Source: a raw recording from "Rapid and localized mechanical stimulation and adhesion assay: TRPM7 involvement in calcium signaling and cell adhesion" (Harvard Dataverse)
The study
The authors briefly vibrate the gel beside human umbilical vein endothelial cells (HUVECs) with a glass probe and record intracellular calcium. One series varies gel coating; another compares TRPM7 siRNA with non-targeting siRNA.

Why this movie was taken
It is one of many single-field recordings, collected to compare conditions. This is the full-coating control of the coating series: 20 kPa polyacrylamide, Sulfo-SANPAH-activated and fibronectin-coated, no siRNA, 37 °C. Left: DIC. Right: same field, YPet/ECFP ratio of the Cameleon calcium sensor (higher = more calcium), log scale from blue (1.5 or less) through cyan, green and yellow to red (5 or more). Brightness follows sensor fluorescence; colour in dim areas is unreliable. 40x widefield; pixel size not recorded (about 0.4 µm, inferred). 17 unevenly spaced frames at 0, 30, 60, 90, 120, 215, 220, 225, 235, 245, 255, 265, 275, 285, 315, 345 and 375 s. The stimulus (about 207 Hz, probe 6 µm from the cell edge) falls in the unfilmed gap between frames 5 and 6; probe position is not logged. Fluorescence was smoothed, background-subtracted and aligned; no bleach or drift correction.

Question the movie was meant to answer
How does the calcium ratio after the stimulus compare with that before it, in time and across the field?

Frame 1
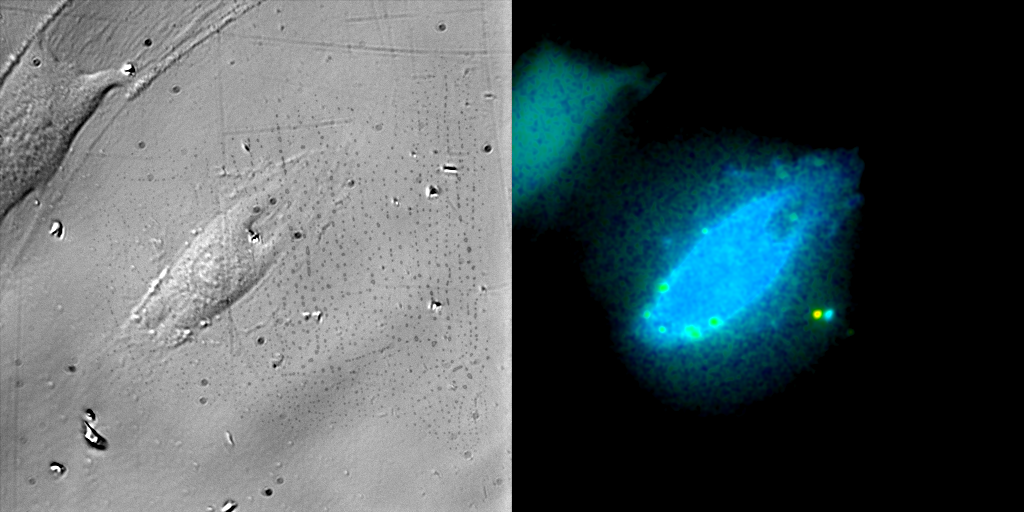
A human umbilical vein endothelial cell sits spread on a soft gel, gripping fibronectin through integrins that link the gel to its actin cytoskeleton. In the vessel such cells line the wall and sense flow and stretch. In endothelium generally, pulling on these links can open calcium-permeable channels, perhaps including TRPM7, and calcium release from the endoplasmic reticulum can amplify the entry. Pumps normally hold cytosolic calcium near 100 nM, so even modest opening can produce a signal. The experiment will shake the gel beside the cell, so that force should arrive largely through its adhesions. Cameleon reports the response, because calcium-bound calmodulin folds the sensor and raises FRET from ECFP to YPet.

Before stimulation, the central cell appears to be at rest: its ratio is low and fairly even across the thick, elongated body, with no wave or local hot region. A thin lamella surrounds the body, too weakly fluorescent to read reliably. The neighbouring cell reads slightly higher, which could reflect higher resting calcium or its dimmer sensor signal. High-ratio dots along one end and flank of the body coincide roughly with granular structures in DIC; they are probably vesicles or adherent autofluorescent debris rather than calcium microdomains. One frame cannot show whether this baseline is steady.

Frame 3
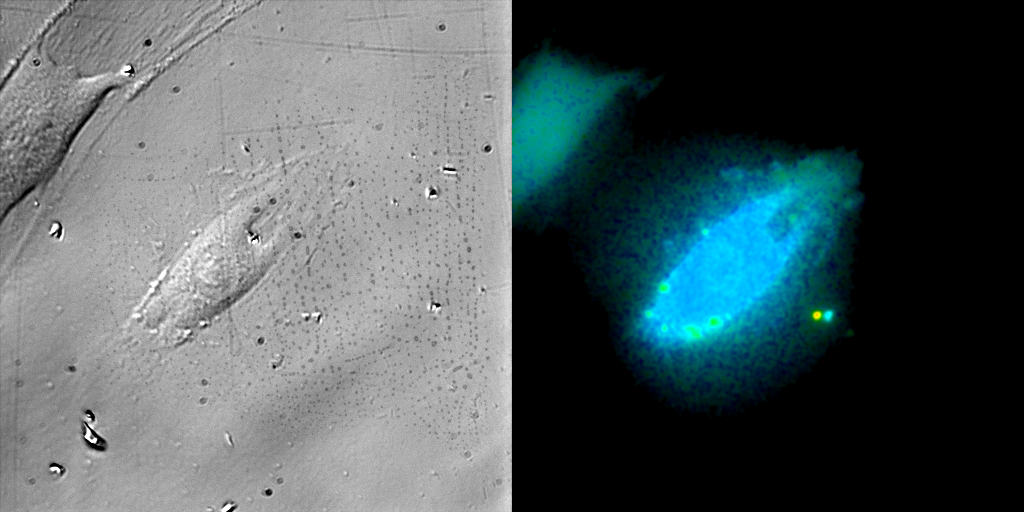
While most of the central cell stays at rest, the end facing away from the neighbour appears to raise its calcium locally, before any vibration; this third frame belongs to 60 s in the recording schedule. That tapered end still matched the low ratio of the body one frame earlier, then its tip and the adjoining lamella shifted coherently to a higher ratio. The body remains low and nearly even, so no cell-wide wave is visible, although 30 s sampling could miss a brief one.

Unstimulated endothelial cells are known to produce local calcium events, through ER release by IP3 receptors or entry through membrane channels. Here, traction on adhesions at the cell's end could probably open such channels, while pumps, mitochondria and buffers limit spread. DIC shows no clear matching retraction or protrusion. Because the end is dim, slight focus or background changes remain possible, and the next frames must show whether the rise persists. The neighbour and granular spots change little.

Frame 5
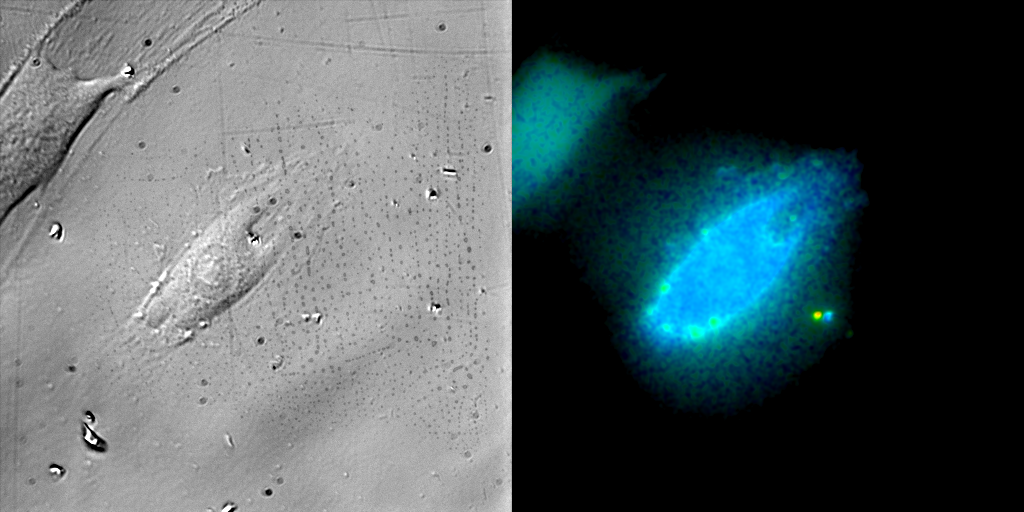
The far end of the central cell has returned to rest, so its local calcium rise was brief. The tip and adjoining lamella were already back near the body's low ratio one frame later (90 s in the schedule) and remain there now, at 120 s. The rise therefore appears in only one frame and lasted under 60 s.

If it was real, channel closure or the end of ER release probably let plasma-membrane and ER calcium pumps clear the ion. Free calcium could cross much of a cell within tens of seconds, so the quiet body suggests a small release, removed or buffered near its source. The other margins did not shift with it, which favours a local event, but a single dim frame cannot exclude an artefact.

The body, neighbour and granular spots hold nearly steady in ratio. The cell is not mechanically still, however: in DIC the flank of its granule-bearing end creeps inward, toward the tapered end, by roughly 1 µm over this minute, as a slowly retracting rear would. The cell therefore already carries traction before it is shaken, without a calcium rise at the retracting end. This last pre-stimulus frame gives a low baseline, though a later small rise at the tapered end alone would be weak evidence of a vibration response.

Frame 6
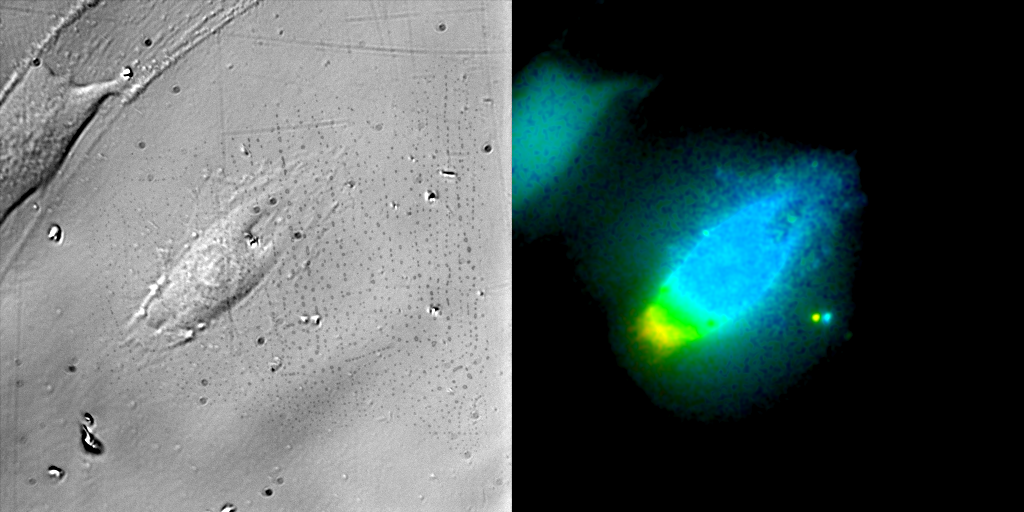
In this first frame after the vibration (215 s in the schedule), calcium has risen strongly at the central cell's granule-bearing end, opposite the tapered end that flickered earlier. The ratio there climbs from about 1.9 to about 3.6 and falls by half within roughly 10 µm, to near baseline in the body. Nearby lamella also reads higher, while the tapered end and neighbour stay low. This rise is about ten times the earlier flicker and sits in readable cytoplasm, so noise is unlikely to explain it.

The vibration probably strained adhesions here and opened calcium-permeable channels, perhaps with ER release. In HUVECs vibrated on similar gels, chelating external calcium abolished most responses, and strain was largest near the probe (PMC3203865), so entry is the likelier trigger. The steep gradient suggests an ongoing local source against buffers and pumps, or a wave caught starting out; one frame cannot distinguish them. DIC shows no rupture; this end sits slightly further inward than before the gap, in line with its earlier slow creep. A small membrane leak or spontaneous release remains possible. The unfilmed gap hides the onset, and without the probe's position we cannot say this end was nearest.

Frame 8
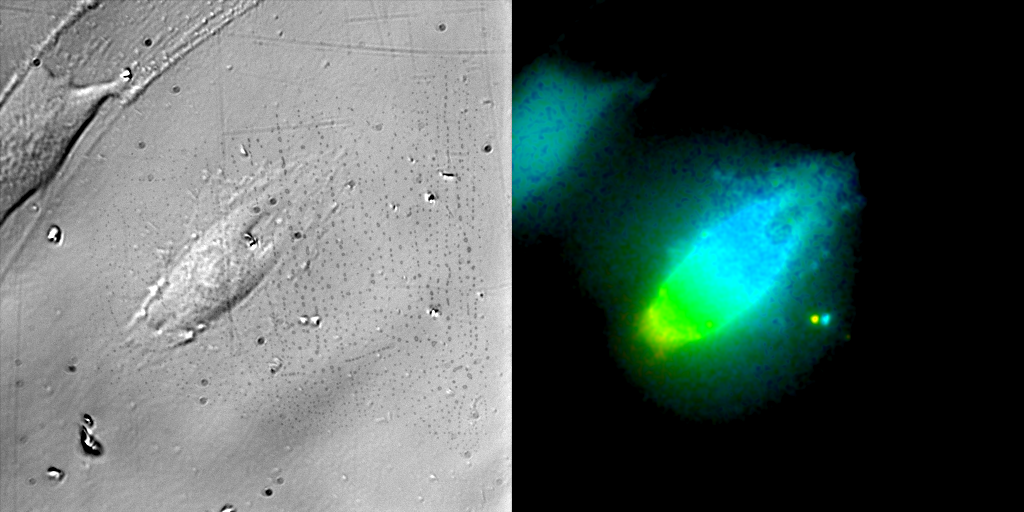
Over these 10 s (215 to 225 s in the schedule), the central cell first gains more calcium at its granule-bearing end and passes it into the body, then loses its peak. At 220 s that end reaches about 3.9 and the half-height of the rise has moved roughly 9 µm into the body, so net entry or release was still outpacing removal. By 225 s the peak has dropped to about 3.2, but the half-height has not advanced further, and only a faint foot, about 0.15 above rest, reaches mid-body.

Calcium thus spread while the source was strong and stalled as it weakened. An advance of about 2 µm per second that stops and fades fits buffered diffusion better than a self-amplifying ER wave, which would be expected to keep moving with a steep front. Some IP3-receptor release could still assist the spread. Channel closure and calcium pumping probably lower the peak.

The tapered end and its lamella also rise slightly at 225 s, above the quieter cytoplasm between them and the main gradient. This could be a second small source, but the region is dim and flickered before stimulation. The neighbour stays steady, arguing against cell-to-cell spread so far, and DIC shows no retraction in these seconds.

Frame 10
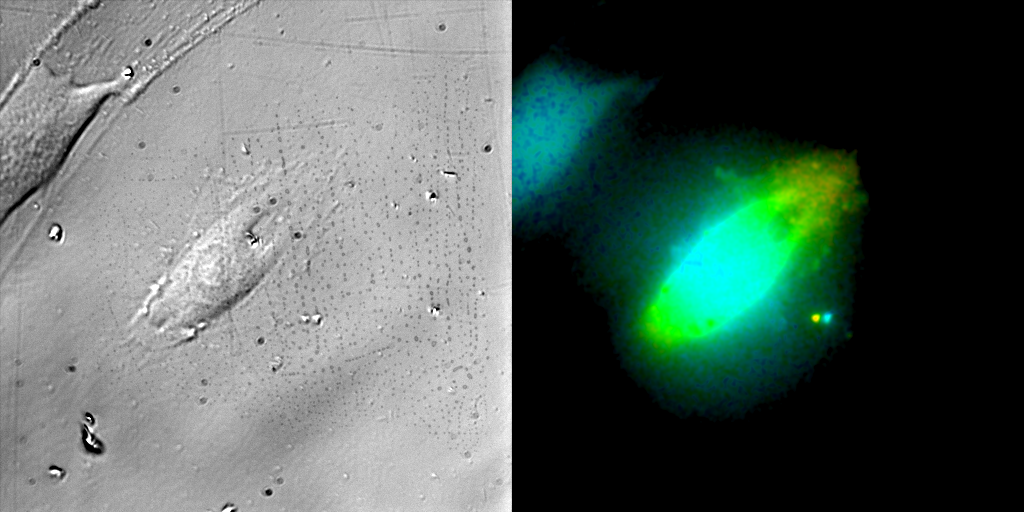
The central cell now signals from both ends, in sequence. By 235 s in the schedule, calcium at the granule-bearing end has fallen most of the way to rest, to about 2.3, while the tapered end and its lamella have climbed to about 3.1 to 3.5. The middle of the body was practically at rest then, so simple diffusion from the first end cannot explain this rise, although a brief wave could slip between frames. By 245 s the tapered end is still high, the granule-bearing end has risen again to about 2.8, and the whole body is above rest, least at its centre (about 2.05).

A fall and rebound points to repeated local release or entry. IP3-receptor release followed by ER refilling, or channels reopening under adhesion tension, could both do this. The gradient now falls from each end to a shared minimum at mid-body, so calcium is probably diffusing inward from two separate sources.

The tapered end's ratio is uncertain because it is dim, but the change is large and coherent. Its pre-stimulus flicker now looks more credible, which also leaves spontaneous activity possible. The neighbour stays low, and DIC shows no abrupt retraction.

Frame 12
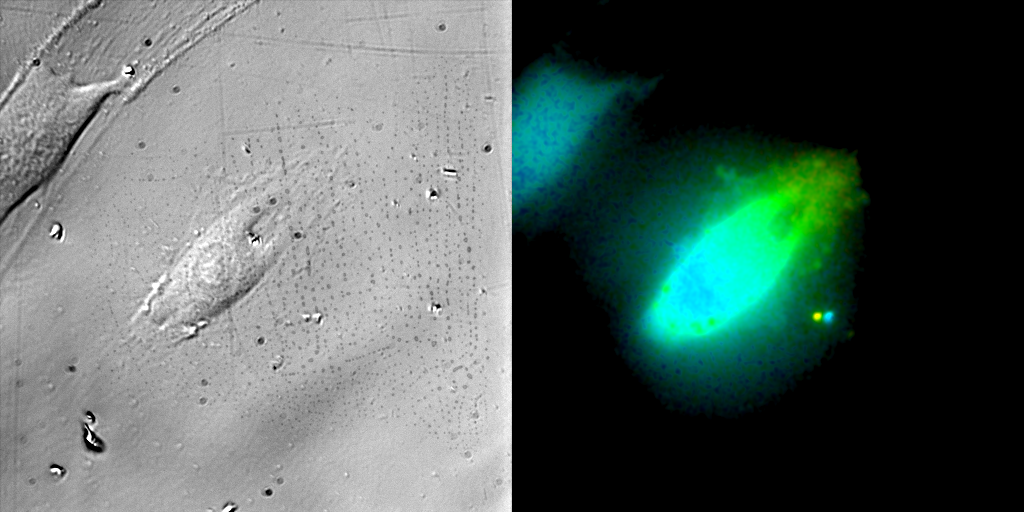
The tapered end of the central cell is now the main calcium source, and the whole cell first receives calcium and then clears it. At 255 s in the schedule, the rise is graded from about 3.4 at that end to about 2.9 near the thick body's end and 2.3 at mid-body, and even the granule-bearing end and the far lamella stay above rest. Calcium averaged over the cell is at its highest of the recording so far. The granule-bearing end has already dropped from its second rise to about 2.3, so that peak lasted under 20 s. By 265 s the body has fallen sharply, with the lowest ratio in the half nearer the granule-bearing end. The tapered tip and lamella remain raised, near 3.

The broad slope fits diffusion from a continuing source at the tapered end, though ER release may extend its reach. Fast recovery in the body suggests that calcium pumps and organelle uptake are outpacing supply there. The thin lamella has much membrane per volume, so modest channel entry could keep it high, but its dim signal limits this reading.

The granular spots fall with the cytoplasm around them while staying above it, as fixed-ratio vesicles or debris seen through changing cytoplasm would. The neighbour stays low, and DIC shows no abrupt contraction.

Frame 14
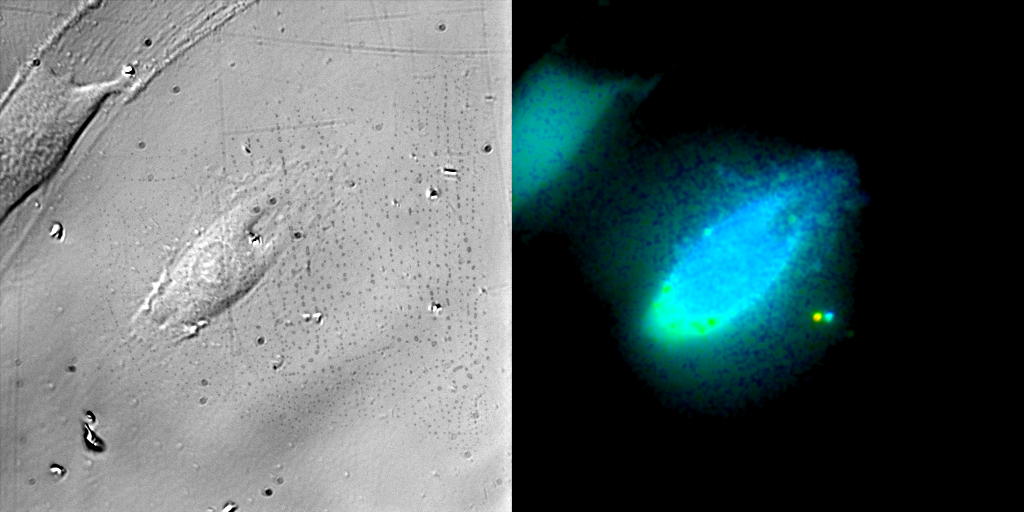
The tapered end of the central cell has stopped supplying calcium and cleared it quickly. Its ratio falls from about 3.0 at 265 s to about 2.2 by 275 s, then reaches the low ratio of the body by 285 s in the schedule. Channel closure or the end of ER release probably let the pumps dominate, and thin lamella, with much membrane per volume, should empty fast once entry stops.

The granule-bearing end does not clear with it. It stays at about 2.1 to 2.2 through 285 s, with a short gradient into a body that has returned almost to rest. With recovery this fast elsewhere, a raised end probably needs continued weak entry or release, though slower local removal could also hold it up. Any lift at 275 s is below 0.1 in ratio, too small to call a new pulse. The two ends thus shut down at different times, which suggests local sources and stores rather than one cell-wide process. The neighbour stays nearly steady, and DIC shows no abrupt contraction or sign of damage.

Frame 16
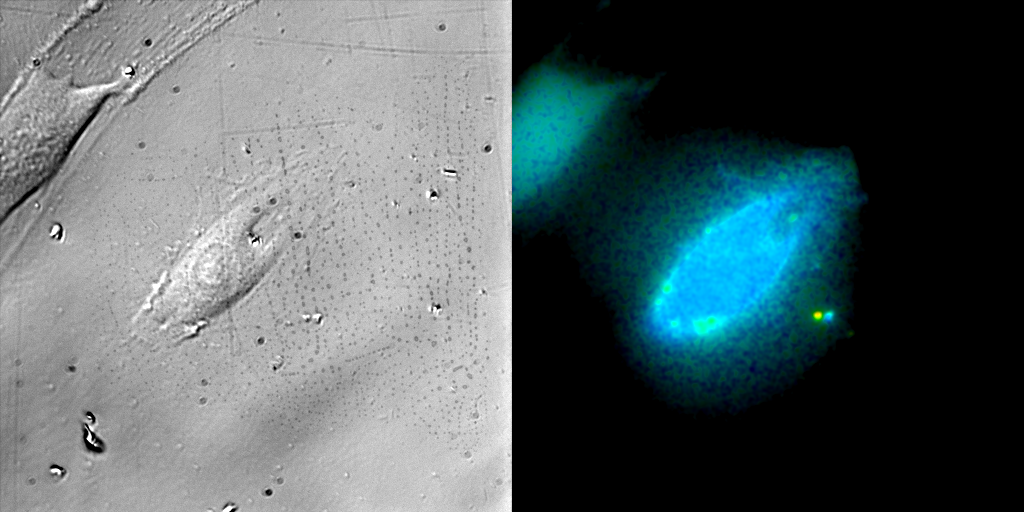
The central cell has cleared its last raised region and is back at rest at both sampled times, 315 and 345 s in the schedule. The granule-bearing end falls from its lingering 2.1 to the body's resting ratio of about 1.9 by 315 s, so its weak residual supply has ended or been outpaced. Calcium pumps and ER uptake probably removed the ion once the source closed.

Full recovery argues against a lasting membrane tear, and DIC shows no rupture. It fits channels that close as strain relaxes, or ER stores and IP3 signalling running down. The flank of the granule-bearing end creeps inward again by about half a micrometre across this interval while its calcium is low, so this slow retraction does not need a calcium rise there. The peaks of single pulses at the granule-bearing end lasted under 20 s, so two quiet frames 30 s apart cannot prove that pulsing has stopped.

The outermost tip of the tapered end reads slightly higher at 345 s, near 2.0, similar in size to the flicker at 60 s but confined to a smaller, dim margin. It is too weak to count as an event, yet it is where a renewed local release would first show. The granular spots remain above the resting cytoplasm, still favouring vesicles or debris, and the neighbour is steady.

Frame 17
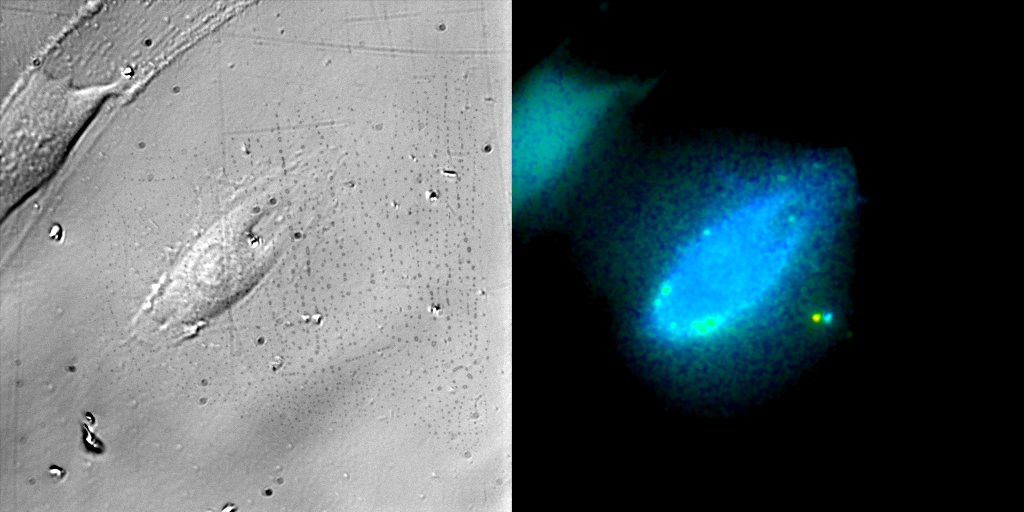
The central cell remains at rest at 375 s, its third quiet sample in a row. The body sits near a ratio of 1.85, and the slight lift at the tapered tip at 345 s has gone. Calcium pumps and ER uptake are probably again balancing a small resting leak. The neighbour and granular spots hold steady in ratio, and DIC shows no abrupt late retraction; over the whole recording the granule-bearing flank has crept inward by about 3 µm, as in a slowly moving cell.

Across the movie, calcium after the vibration rose first at the granule-bearing end, then at the tapered end, with a second rise at the first end at 245 s. It lifted the whole cell at 245 and 255 s and had subsided by 315 s. Every frame from 215 to 285 s showed a raised region, so even 30 s sampling would probably have caught such activity before the stimulus, when only one dim flicker appeared. That favours a response to vibration, probably strain-opened channels with ER release, as inhibitors indicate in HUVECs vibrated on similar gels (PMC3203865). One cell with a hidden onset cannot exclude spontaneous signalling or identify the channel.

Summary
This endothelial cell holds cytosolic calcium low with pumps and ER uptake, and grips the fibronectin gel through adhesions that could pass strain to channels. From 0 to 120 s (schedule times) it rested near a ratio of 1.9, apart from one dim flicker at its tapered end at 60 s. By 215 s, after the unseen vibration, the granule-bearing end had risen to about 3.6. That rise reached 3.9 and spread into the body by 220 s, then fell at 225 s without spreading much further. The tapered end took over at 235 s. Both ends were raised at 245 s, with a slight lift throughout the body. The tapered end dominated at 255 s, when calcium averaged over the cell peaked near 2.6, and at 265 s; it cleared by 285 s, while the granule-bearing end lingered at about 2.1 to 2.2. The cell was at rest at 315, 345 and 375 s. Local entry or ER release, followed by buffered diffusion and pumping, probably explains these rises. DIC showed no rupture or abrupt contraction, only a slow inward creep of the granule-bearing flank, about 3 µm in all, that began before the stimulus.

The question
The movie answers this partly. Calcium is clearly higher after the stimulus: the granule-bearing end reaches 3.9 and the tapered end about 3.5 between 215 and 265 s, against about 1.9 at 0–120 s, and the rise is transient, gone by 315 s. Spatially it is uneven, starting at one end in the first post-stimulus frame and moving to the other; the centre of the body rises less and later, to about 2.3 at 255 s, when every part of the cell is above rest. The neighbour shows no rise. The onset, latency and possibly the true peak lie in the unfilmed gap, and without the probe's position the pattern cannot be related to distance from it. One cell without a sham control cannot prove causation, and dim lamella ratios are approximate. Other fully coated cells vary: two showed a rise at one side in the first frame that faded within about 15 to 35 s, and one showed no clear rise at first but a brief local rise about 100 s after imaging resumed.

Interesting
The two ends of the cell rise largely out of step, overlapping at 245 s. They may hold separate stores or channel clusters that recover independently, or a fast wave may pass between frames. In HUVECs vibrated on similar gels, spread of the response to the far side needed phospholipase C and ER calcium (PMC3203865), so the second end may depend on release rather than strain. I am fairly sure of the sequence, unsure of the cause. Imaging at several frames per second, with calcium-free medium or IP3-receptor block, would separate these.

The tapered end that flickered at 60 s later became the longest-lasting source. It may be a primed site, with dense adhesions or ER near the membrane, that vibration amplifies; in other cell types traction alone evokes Piezo1 calcium flickers near force-bearing adhesions (PMC6685976). The flicker stands well above the noise of neighbouring frames, but it is one dim frame, so my confidence in the link is low. Longer baselines, sham stimulation, and paxillin and ER labels would test it.

The neighbour stays quiet while the central cell signals, although its own margin creeps too. Strain may fade with distance, or the cells may lack effective coupling or ATP signalling. I am confident of the silence at sampled times only. Moving the probe beside the neighbour, tracking beads in the gel, and adding ATP would distinguish weak strain from an unresponsive cell.

